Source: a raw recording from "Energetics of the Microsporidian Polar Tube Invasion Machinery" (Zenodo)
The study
The authors film live spores of the microsporidian Anncaliia algerae in a polar tube firing (germination) assay. The polar tube is the parasite's invasion apparatus. Methylcellulose (0, 0.5, 1, 2, 3 or 4%) thickens the medium; 0% is the control.

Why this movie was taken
It is one of many single-spore clips collected to compare firing across medium viscosities. There is one greyscale panel of high-speed transmitted light (exact contrast method uncertain) and no fluorescent marker; brightness reflects refraction and focus. The field is 35.8 µm wide by 53.8 µm high, 0.1524 µm per pixel, with 261 frames 7.59 ms apart (about 132 per second), 0 to 1.97 s. Time 0 is only the clip start; the germination trigger, its timing and the temperature are unknown. The authors cropped in space and time around one spore, but other spores or their tubes may be in view, and the record does not mark which spore is the target. Light smoothing and a fixed nonlinear contrast curve boost faint detail, so grey levels are not linear. No z-stack is described, so out-of-focus parts may be blurred or missed.

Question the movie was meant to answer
In 1% methylcellulose, does a polar tube fire during the clip and, if so, when, along what path, how far and how fast?

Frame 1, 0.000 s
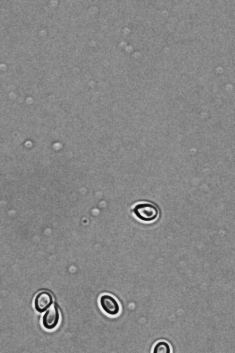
These are spores of *Anncaliia algerae*, a microsporidian that must get its contents into a host cell to grow. Each spore has a stiff protein and chitin wall around the infectious sporoplasm, a posterior vacuole, and a polar tube coiled inside and attached at the anterior pole by the anchoring disc. From other work, germination is thought to raise internal pressure, probably through water influx and vacuole swelling, until the tube bursts through the thin apical wall. It then turns inside out, lengthening at its tip to many times the spore's length, and cargo passes along it. The whole process takes under 0.5 s in *Encephalitozoon* but about 1.6 s in *A. algerae* (PMC10381864). Methylcellulose adds viscous drag outside the spore, so this clip tests how firing copes with that load.

At clip start no spore has a visible extruded tube. Five spores are in view, one cut off by the field edge; the whole ones are roughly 3–4 µm long, and their strongly refractile outlines fit intact walls with dense contents. The isolated spore tapers to a point bearing a tiny dark nub, perhaps its apical pole and possibly the start of wall rupture, though spore tilt could give the same look. One of the touching pair is also tapered, toward its neighbour. One frame cannot show which spores, if any, have been triggered.

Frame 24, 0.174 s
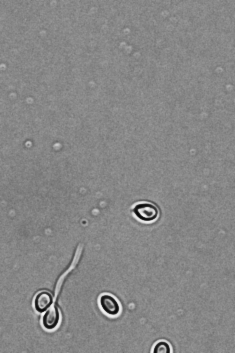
The tapered spore of the touching pair has germinated: its polar tube breaks out at the pointed apex, beside its neighbour, and everts into the medium. A bud first stands out at the apex at about 0.045–0.055 s and is a clear stub by 0.068 s. Growth starts slowly, reaching about 2 µm by 0.114 s, then jumps to roughly 6 µm at 0.144 s and 10 µm at 0.174 s, near 130 µm/s. Probably the tube first had to clear the apical wall before spore pressure could drive it freely, even against methylcellulose drag.

The bend stays where the tip was at 0.144 s while new tube extends beyond it, supporting lengthening at the tip by eversion rather than a shaft pushed from its base. The tip turned there where a small particle had lain, and its advance roughly halved, to about 0.8 µm per frame for two frames, before picking up again, so a collision probably deflected it. The spore's outline barely changes, fitting a stiff wall. The isolated spore's nub is unchanged, which weakens the earlier idea of wall rupture.

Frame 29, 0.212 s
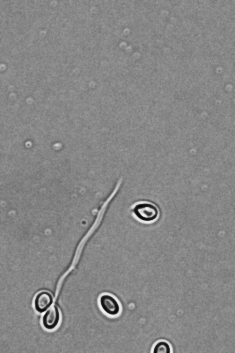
The germinating spore is now everting its polar tube much faster. Over these 38 ms the tube roughly doubles in length, from about 10 to 22 µm, averaging near 310 µm/s against about 130 µm/s before. The advance per frame also rises, from about 2 µm to nearly 3 µm, so the tube is still accelerating.

The part already outside keeps its bends in place while all the new length appears beyond the old tip, which strengthens the case for eversion. A shaft pushed from its base would drag more surface through methylcellulose as it lengthened. A stationary everted tube meets new medium mainly at its tip, which may explain how it can speed up under load. Release of stored spore pressure, or easier uncoiling of the remaining tube, probably drives the gain, but neither is visible.

The tip passes close to two small particles with little deflection. The spore's outline is essentially unchanged, no cargo can be distinguished in the tube, and no other spore has fired.

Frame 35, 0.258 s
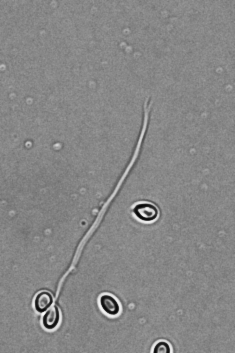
The spore is still everting its polar tube, but the in-plane advance has passed its fastest phase. The tube grows from about 22 to 35 µm in 46 ms, averaging near 290 µm/s. That average hides a steady decline: the tip first covers about 3.3 µm per frame (above 400 µm/s), then only about 1.5–2 µm (near 200 µm/s) over the last two steps. The drive may be weakening as spore pressure is spent, or friction may be rising as contents and uneverted tube move through a longer conduit.

Inside the spore the dark centre is now clearing: it turns markedly paler from about 0.21 s onward, while the unfired spores stay the same. Coiled tube and dense contents leaving, or a watery vacuole expanding into their place, would both do this without changing the wall's outline, which is steady.

Part of the slowing may be only apparent. In the current frame the tip splits into two faint lines, most likely because the tube is tilting out of focus, which would hide some of its true length; a splayed tip is less likely but not excluded. The older shaft holds its path while the new segment gradually curves, again fitting growth at the tip. No cargo is distinguishable in the tube, and the other spores remain unfired.

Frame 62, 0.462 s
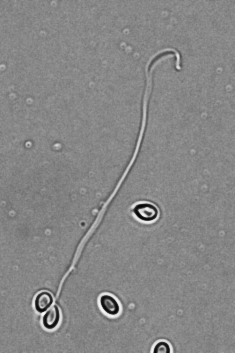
The spore has nearly finished the fast lengthening of its polar tube, and the far end is now bending rather than advancing. The in-plane path grows from about 35 to 47 µm, but its rate falls from about 150 µm/s just after 0.258 s to roughly 40–70 µm/s by 0.33–0.42 s, then shows little or no net gain. Probably the coiled reserve is running out or the driving pressure is fading; growth in depth could hide some length.

The spore's interior pales in step with this discharge. Its dark centre brightens steeply until about 0.3 s and has almost levelled off by 0.46 s, just as eversion slows, and the bright apical taper closes into a rounded end. The unfired spores do not change. This fits dense tube and contents being displaced from the spore, probably by an expanding vacuole, although brightness cannot say what left.

The distal tube turns sideways after 0.29 s. From about 0.39 s its already exposed end also moves, swinging into a backward hook by 0.462 s. Late eversion is therefore not simply leaving a fixed track: this end is flexible, and residual eversion, internal flow or tube relaxation could reorient it. Its shifting contrast fits passage through focus, making the earlier splayed-tip idea unlikely. The proximal shaft and spore wall hold their shape, and no sporoplasm has visibly emerged.

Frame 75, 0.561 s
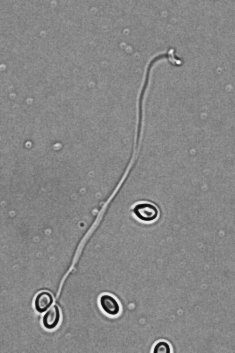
The polar tube is now curling at its far end rather than visibly lengthening. The last 2–3 µm folds back toward the shaft by 0.515 s and then crosses it, swinging through roughly 150° in 0.1 s and slowing along the way. The in-plane path shows no clear gain, although two bright spots, at the tip and the sharp bend, suggest parts running in depth that could hide a little length. The compact end is therefore folded tube, not a sporoplasm droplet.

The distal shaft also shifts sideways by roughly 0.6 µm, and a change to a dark-centred profile spreads over 10 µm back toward the spore. The shift favours the tube moving through focus, though contents altering its refraction remain possible. Probably the end is relaxing toward an intrinsic curvature, perhaps with slight residual eversion or internal flow twisting it, while methylcellulose damps the motion. The proximal shaft stays fixed, and the other spores remain unfired.

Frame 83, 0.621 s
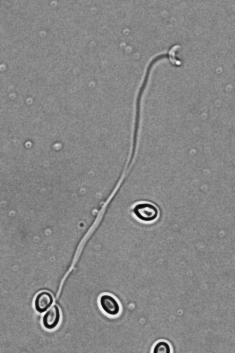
The polar tube's fast advance is over, but its far end is still changing. It opens from a tight fold into a C as the upper arm, probably the free tip, extends outward by about 1 µm at roughly 16 µm/s, while the lower bend and the root of the arm stay put. Slow residual eversion would lengthen the arm this way. The tip was a bright spot just before, as if pointing along the focal axis, so tube rotating out of depth could account for the gain as readily.

The middle of the distal shaft drifts sideways by another 0.5 µm or so, while the bend near the tip and the proximal half barely move. The dark-centred stretch also spreads roughly 3 µm further toward the spore. Cargo entering from the spore should advance the other way, so this spread, alongside the sideways drift, further favours tube tilting or moving through focus, though internal changes are not excluded. Elastic relaxation slowed by methylcellulose is probably driving the shaft's drift. No sporoplasm is visible outside the tip, and the other spores remain unfired.

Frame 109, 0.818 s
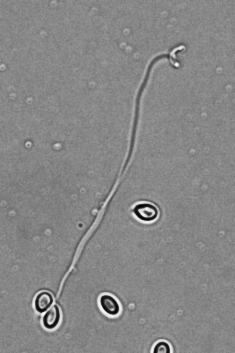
The fired tube is still lengthening at its far end, but far more slowly. The free arm gains roughly 0.6 µm in 0.2 s, about 3 µm/s against about 16 µm/s in the previous interval, and straightens so that the open C becomes more Y-like. Its root stays nearly fixed and its older part keeps its course, as slow eversion at the tip would leave it; elastic uncurling or an arm rotating into the focal plane could add to the apparent gain. A distinct bright end now stands out on the free arm. The lower bend shifts only a few tenths of a micrometre.

The mid-distal shaft drifts sideways by a further 0.4 µm or so, while the dark-centred stretch creeps about 1 µm toward the spore; their continued pairing supports a tube slowly tilting or settling through focus. The shaft's slowing fits elastic relaxation damped by methylcellulose, though medium drift could contribute. The proximal shaft and spore wall hold steady, no sporoplasm is visible at the tip, and the other spores remain unfired.

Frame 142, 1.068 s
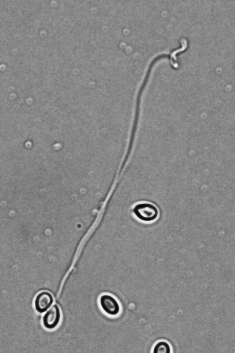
The far end of the polar tube is probably still everting, very slowly. The free arm gains roughly 1 µm of visible length over 0.25 s, about 4–5 µm/s, or around 1% of peak firing speed. The new stretch turns away from the arm's earlier direction, leaving a bend close to where the tip lay at 0.818 s. Tube added beyond a nearly fixed bend repeats the tip-growth pattern seen during fast firing.

The rate is also steady and slightly faster than in the previous interval, unlike a fading elastic recoil. Tube rotating up from depth could still mimic growth. If real, residual spore pressure is probably driving the last length out.

The free end looks slightly rounded, but blur could explain that, and no distinct sporoplasm droplet is visible. The part of the shaft nearest the hook has settled, while the mid-distal shaft still drifts sideways by about 0.3 µm. The other spores remain unfired.

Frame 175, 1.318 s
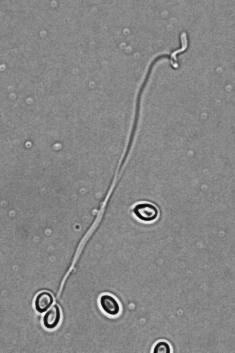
The germinated spore is probably still everting the last of its polar tube at a slow, nearly constant pace. The free arm gains about another 1 µm over 0.25 s, near 4 µm/s, matching the previous interval. The bend behind it stays put while the new segment straightens beyond it, and the rest of the shaft hardly moves. This strengthens the case for tip eversion over elastic recoil, which should fade, though an arm rotating up from depth could still lengthen in projection.

Methylcellulose drag alone is unlikely to set this pace, since the same medium allowed growth about a hundred times faster. Weak residual spore pressure, or friction along the long, bent tube, is more likely limiting.

The end that looked rounded at 1.068 s is now part of a straight, blunt segment, so it was probably not an emerging sporoplasm droplet. This segment looks slightly broader than the arm below the bend; focus or contents could explain that. The other spores remain unfired.

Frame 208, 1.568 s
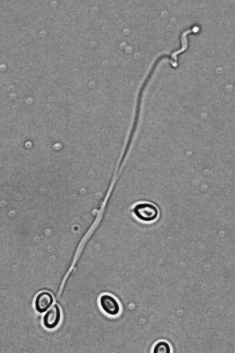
The germinated spore has probably reached the end of eversion and begun releasing cargo, about 1.5 s after the tube emerged. The free tip flares at 1.548 s, and within 20 ms a compact, strongly refractile body just under 1 µm across sits there; it was absent at 1.541 s. Sporoplasm emerging from the opened tube is the likeliest reading. A final segment turned steeply toward the focal axis could also look like a bright dot, as the lower bend does, so the body needs to persist or grow to confirm this.

Before it appears, the arm bends sideways and adds nearly 2 µm beyond a stationary bend, at about 4–5 µm/s until 1.485 s, then at roughly 15–30 µm/s. Lengthening through yet another fixed bend further favours slow tip eversion over recoil. The late speed-up suggests resistance eased near the end, though tilt could exaggerate it.

As the body appears, the curved shaft just behind the hook also shifts by about 0.3 µm and straightens slightly, perhaps responding to pressure released at the tip. The spore wall stays rigid, and the other spores remain unfired.

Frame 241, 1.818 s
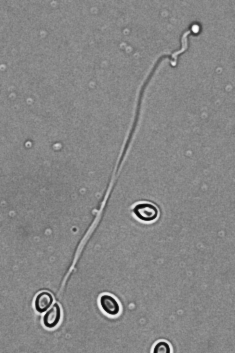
The germinated spore has probably finished everting its tube and is releasing sporoplasm at the tip. The refractile body seen at 1.568 s persists for the full 0.25 s, rounds up and swells from about 0.8 to roughly 1.1 µm across. Half of that growth comes in the first 40 ms, after which swelling is slow. This strengthens the droplet reading over a tube segment turned along the focal axis, although defocus could exaggerate the swelling. The free arm keeps its bends and gains no clear length behind the body, so any remaining flow probably goes into the droplet.

If it is a sphere, its volume would roughly double, to somewhat under 1 µm³. That is only a fraction of the spore's volume, so delivery is probably incomplete, or the sporoplasm is still compact. An early burst followed by slow growth fits cargo squeezed through a long, narrow tube by failing pressure.

The curved shaft behind the hook finishes straightening by about 1.6 s. From then on the tube's contrast next to the spore falls by about half, and the spore's dark outline narrows slightly; tube emptying from that end or the spore tilting out of focus could each do this. The spore's pale centre does not change further, and the other spores remain unfired.

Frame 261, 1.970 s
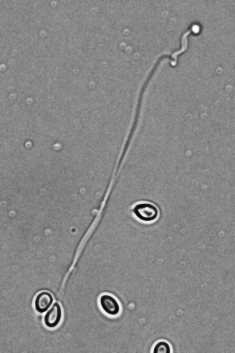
The germinated spore has reached a near standstill at its tube tip, with its polar tube fully or almost fully everted. Over 0.15 s the presumed sporoplasm droplet stays attached at the tip without clearly growing, and the free arm keeps every bend. Persistence supports a real body, but the stalled growth means delivery has paused or become too slow to resolve. Residual pressure may be nearly spent, or the narrow tube may resist the remaining cargo.

The spore itself shifts by nearly 0.2 µm and its dark outline narrows a little more, while its centre, pale since the fast discharge, does not brighten further. The tube beside it stays faint. A spore tilting or working loose fits this better than new emptying, because the neighbouring spore holds still and the interior is steady. Most of the tube keeps its width and contrast, so it is probably still filled.

In 1% methylcellulose, then, this spore fired from about 0.05 s, peaked above 400 µm/s, laid down most of its tube within 0.4 s, and crept to a hooked path of roughly 50 µm in-plane. No other spore fired.

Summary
*Anncaliia algerae* spores are walled capsules that inject their contents through a coiled polar tube. From other work, internal pressure is thought to drive the tube out inside-out and then push cargo through it (PMC10381864). Here one of two touching spores fired, and its tube budded from the apex at about 0.05 s. After a slow start, eversion accelerated past 400 µm/s soon after 0.212 s and slowed by 0.258 s. By then about 35 µm was out, and about 47 µm by 0.462 s. The spore's dark centre paled over the same 0.2–0.46 s, while unfired spores did not change, so dense tube and contents were probably displaced as the tube left. Most bends stayed where the tip had made them, supporting growth at the tip. The far end then hooked and folded, and from about 0.56 s its free arm probably crept on, soon at only 3–5 µm/s. A refractile body, probably sporoplasm, appeared at the tip at about 1.55 s, swelled quickly and then slowly to about 1.1 µm, and stalled. The wall did not collapse during firing, so stored pressure probably drove delivery. The other spores stayed unfired.

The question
Yes, a polar tube fires during the clip, and the movie answers this clearly. The tube emerges at about 0.05 s, and is clear by 0.07 s, from the apex beside the neighbouring spore. It turns and briefly slows at a small particle, runs past the isolated spore in a gentle curve, and ends in a hook with a kinked free arm (0.258, 0.621 and 1.318 s). Speed peaks above 400 µm/s between 0.212 and 0.258 s. The final in-plane path is about 50 µm (1.970 s). Length and speed are answered only partly, because parts of the tube lie in depth and both are minimum estimates. One spore cannot show what 1% methylcellulose changes.

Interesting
First, eversion seems to have a slow tail: after most of the tube is out within 0.4 s, the tip creeps about a hundred times slower until about 1.5 s. A spore from the same study fired without methylcellulose also hooks, creeps through fixed bends and only then releases its droplet, so the tail does not require a thickened medium. Falling pressure or friction inside the tube could limit it. I am fairly confident, though rotation from depth could mimic some growth. Fast three-dimensional imaging of a labelled tube would test this.

Second, the tip body stays below about 1 µm³. In that control spore the droplet reached roughly 2.5 µm across within about 0.1 s and the tube then faded along its length, whereas here most of the tube keeps its width and contrast. Delivery is therefore probably partial or paused. I am confident the body is real, fairly confident that it is sporoplasm. A nuclear or membrane dye and a longer recording would identify it.

Third, from about 1.6 s the tube fades where it meets the germinated spore, whose outline narrows, and by 1.970 s the spore has shifted by roughly 0.3–0.4 µm. The spore could be tilting or loosening from its tube, or that end of the tube could be emptying. Confidence is low. Focal stacks with wall and tube labels would separate these.

